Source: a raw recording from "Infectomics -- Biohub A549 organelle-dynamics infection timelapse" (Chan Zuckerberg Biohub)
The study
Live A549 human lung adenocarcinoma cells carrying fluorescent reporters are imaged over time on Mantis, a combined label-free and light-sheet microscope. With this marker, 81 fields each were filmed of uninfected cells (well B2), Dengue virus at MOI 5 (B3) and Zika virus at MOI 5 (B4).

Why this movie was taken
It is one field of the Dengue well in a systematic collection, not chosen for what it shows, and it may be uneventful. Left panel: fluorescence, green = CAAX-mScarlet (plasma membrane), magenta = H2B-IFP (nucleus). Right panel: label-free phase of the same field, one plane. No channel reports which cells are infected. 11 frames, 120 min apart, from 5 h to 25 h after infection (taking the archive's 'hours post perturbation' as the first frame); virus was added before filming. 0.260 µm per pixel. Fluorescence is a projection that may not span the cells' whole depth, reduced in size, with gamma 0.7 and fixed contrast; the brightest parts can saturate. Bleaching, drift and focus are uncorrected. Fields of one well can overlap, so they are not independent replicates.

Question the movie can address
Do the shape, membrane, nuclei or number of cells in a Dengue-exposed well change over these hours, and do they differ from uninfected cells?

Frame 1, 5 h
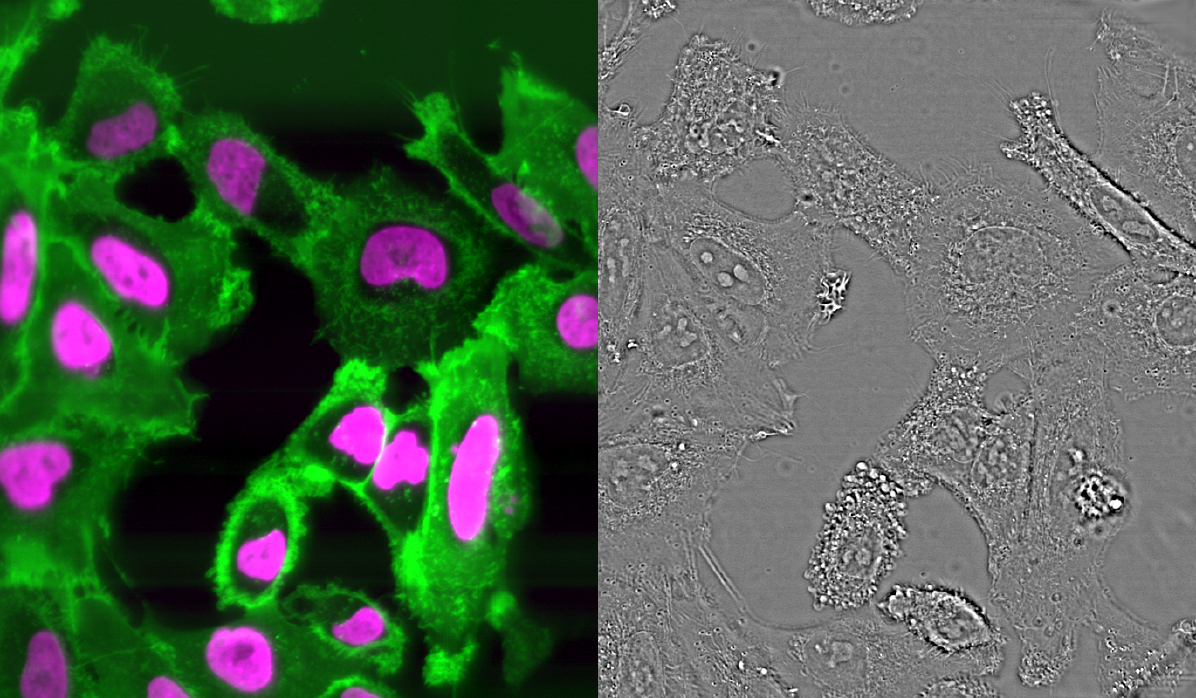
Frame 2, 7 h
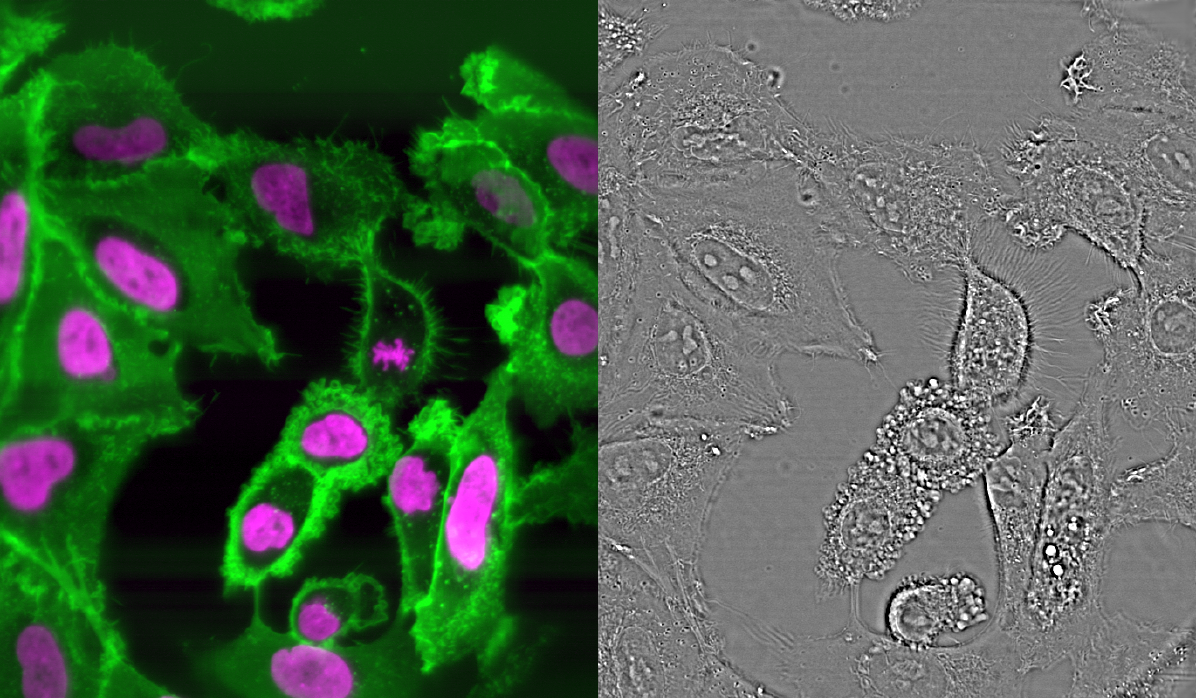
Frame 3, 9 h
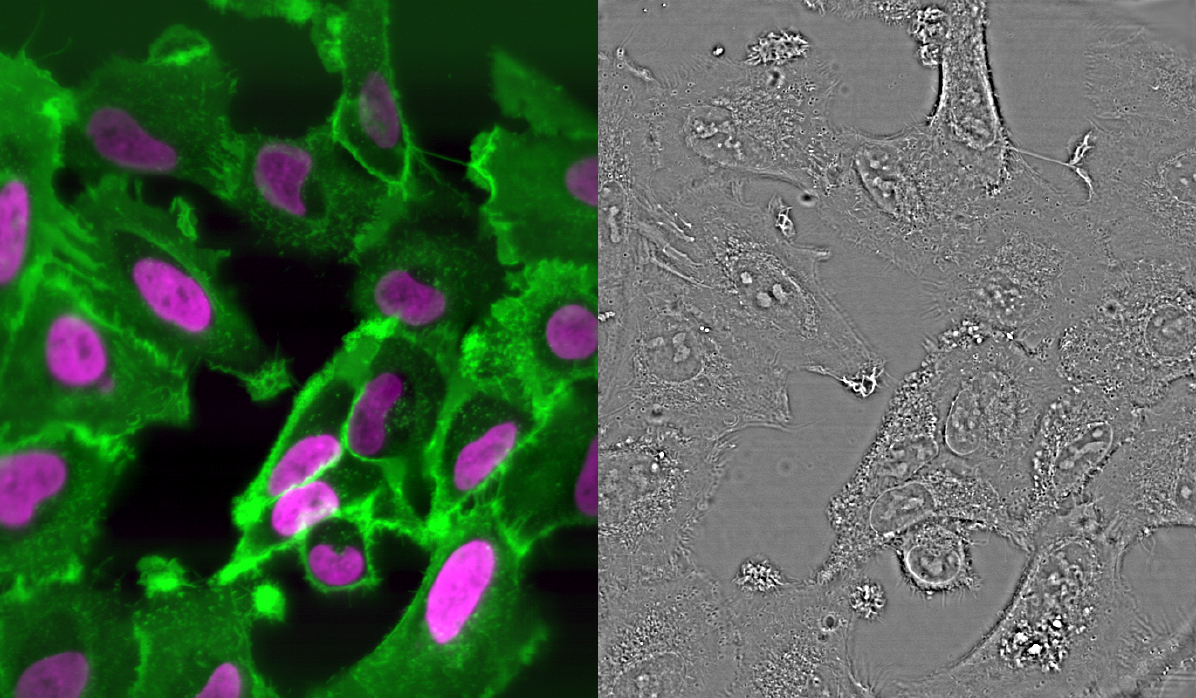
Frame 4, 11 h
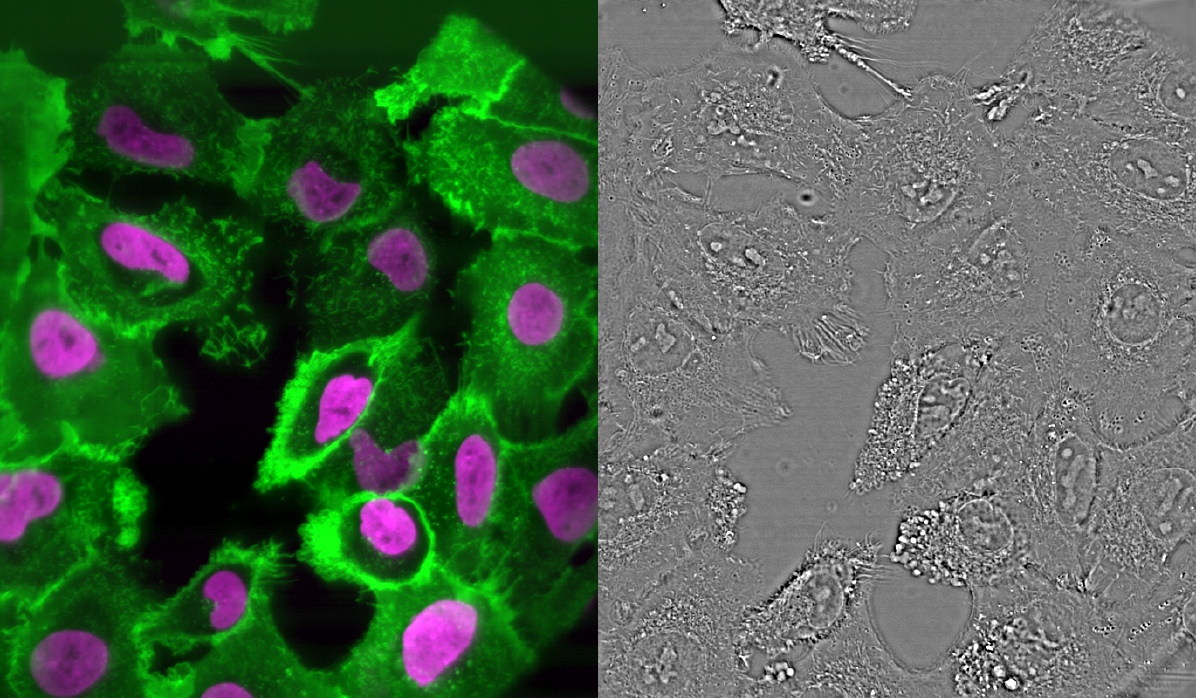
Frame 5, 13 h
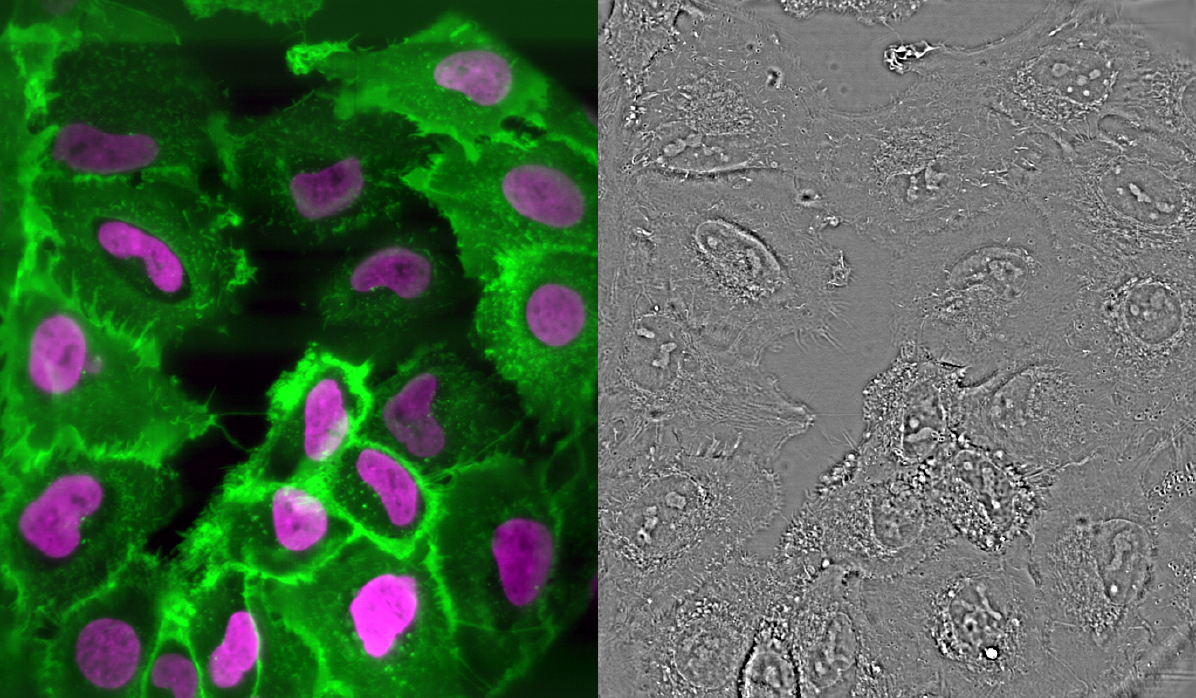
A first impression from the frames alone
Nuclear indentation seems to recur from a mother cell to both daughters, with CAAX puncta in the hollows. The probable mother has an indented nucleus at 5 h. After the 7 h mitosis both probable daughters develop V-shaped or kidney-shaped nuclei, one deeply by 11 h and both at 13-17 h, with CAAX puncta in the hollows. The hollow of the lower daughter changes direction and its puncta stay with it, even when neighbours have moved away. Because the envelope is rebuilt at mitosis, a recurring shape suggests a cell-intrinsic cause, such as a compact centrosome-Golgi-endosome cluster pressing on a soft or lamin-poor nucleus. The daughters later diverge: the upper nucleus becomes a smooth oval while the lower one folds again. Parentage is inferred across two-hour gaps, and notched nuclei also occur in uninfected fields.

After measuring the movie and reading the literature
Notched nuclei in one dividing cell family
In one dividing family (1 of 3 divisions examined) a cell with a notched nucleus had two daughters that each became notched hours later, but unrelated and uninfected cells are notched too, so nothing here shows that the shape is passed on.

The tests that the interpretation needs could not be run or did not favour it. There is one family with a notched mother, no Golgi, centrosome or lamin marker, no drug treatment and no infection marker. Sister nuclei are no closer in solidity than random pairs, and their correlation is not significant.

What is seen is real. A flat, weakly labelled A549 cell has a notched nucleus at 5 h, a cell in the same place divides at 7 h, and both weakly labelled cells that follow become notched (2 of 2), by up to 4.2 and 3.0 µm. They are out of step: the lower is deep at 11 h when the upper is nearly smooth, and both are below 0.93 in 3 of 9 frames. By 25 h both have mostly filled out. Parentage is inferred; H2B content fits roughly, 22% high.

The puncta claim had to be narrowed. They gather in the lower daughter's notch (mean rank .85 over five frames), but in the upper's only in 2 of 4 frames, and not when its notch first forms. Three of nine other tracks in this movie rank above the upper daughter. A shuffle that seemed to single out the family counted repeated frames as independent, and I withdraw it.

Notched nuclei are common: 33/153 nucleus-frames here, and 33/230, 20/94 and 8/122 in three uninfected fields. One fact favours the first reader: pairs notched together in three or more frames are rare, 4 of 282 across six movies. But 3 of those 4 lie in this movie, and in one of them the lower daughter is paired with an unrelated neighbour. In another Dengue field a smooth mother had one strongly lobed and one slightly irregular daughter; in an uninfected field a smooth mother had probable daughters that became oval. These show that a notched mother is not required, though they do not test transmission from one.

Could the processing have made it? The notch outlines, no: phase from a separate single plane shows them from 13 h. A projection can, however, place vesicles lying above or below the nucleus inside a notch, or hide part of a folded nucleus. Depth is untested, and two-hour sampling hides the moment of division and of folding.

The nearest paper opened describes vimentin at nuclear concavities and nuclear dysmorphia in A549. What remains new is one family watched through division. I rate it as ordinary nuclear folding, about 80% likely, with a lineage-shared property at about 8%.

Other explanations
1. Lineage-shared, cell-intrinsic cause (soft nucleus plus centrosome-Golgi-endosome cluster): about 8%. For: both daughters notched together in 3 frames, rare among 282 pairs. Against: 1 family; lower daughter matches unrelated N2 as often; sister mean difference ordinary; upper notch not enriched for puncta at 13-15 h.

2. Slack young nuclei that fold until growth rounds them: part of the best explanation, perhaps half of it. For: both round up by 23-25 h; daughters of another Dengue division are irregular. Against: the upper nucleus is nearly smooth at 9-11 h and notches later; the mother was notched before division; the upper nucleus's projected area does not grow as it rounds (203 at 13 h, 163 square µm at 25 h).

3. Crowding: may shape the lower nucleus at 9-11 h between bright neighbours. Against as the main cause: no neighbour is seen in the notches at 15-17 h. About 10% as main cause, counted within the 80%.

4. Wrong parentage: about 7%. The H2B sum is 22% above expectation.

5. Dengue effect: about 3%. One uninfected field has the same frequency (20/94 against 33/153); the other two are lower (33/230, 8/122), and the other Dengue field is 19/164. No infection marker.

6. Imaging artefact: about 2% for the notches. The position of the puncta in depth is a separate, open matter (see full report).

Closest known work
NEAREST OPENED: PMC11647624 (matching passages). Vimentin filaments often accumulate at the concave side of misshapen MDA-MB-231 nuclei; in A549, vimentin loss largely prevents TGF-beta-induced nuclear dysmorphia. Same: concave nuclei, A549, a cytoplasmic structure in the concavity. Differs: stained images, vimentin rather than CAAX spots, no lineage. Left as new here: only one family watched from a notched mother to two notched daughters.

PMC10308086 (passages): a geometric model with excess lamina area allows deep indentations; its introduction says nuclear shapes arise from cumulative deformation after mitosis. Differs: no sister comparison or vesicles.

PMC12174318 (passages): nuclear envelope invaginations linked to microtubules, DNA damage and Lmna deletion. Differs: MEFs, damage setting.

Not opened, search excerpts only: PMC4350100 (YB-1 loss, lobed nuclei after mitosis); PMC11853475 (recycling endosomes gather round the centrosome); PMC6039982 (A549 pedigree correlations under a toxin).

PMC7290758: opened by word search for indentation terms, no match; its abstract opening says the Golgi is compact in G1.

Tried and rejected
- Puncta by angle: did not show consistent enrichment and was contaminated by bright edges; replaced by the local-contrast test.
- Pooled puncta in notches, six movies: mean rank .53, .52, .67, .42, .63, .43; significant only in uninfected field 000006 (p = 0.003, frames not independent). No general enrichment.
- Family-versus-rest shuffle, p = 0.002: withdrawn as pseudo-replicated; the per-cell count in a check replaces it.
- Sister correlation and mean difference: no excess, low power with one pair.
- Joint-notch count: uses automatic tracks, at least one of which switches cells.
- Uninfected notched cell in 003002: carries a micronucleus-like body in the notch, so not a match.
- The a check contour of the lower nucleus at 11 h merges neighbours; discarded.
- Not possible here: same-age sister and non-sister pairs in number, Golgi/centrosome/lamin markers, drug tests, infection state, depth of the puncta.

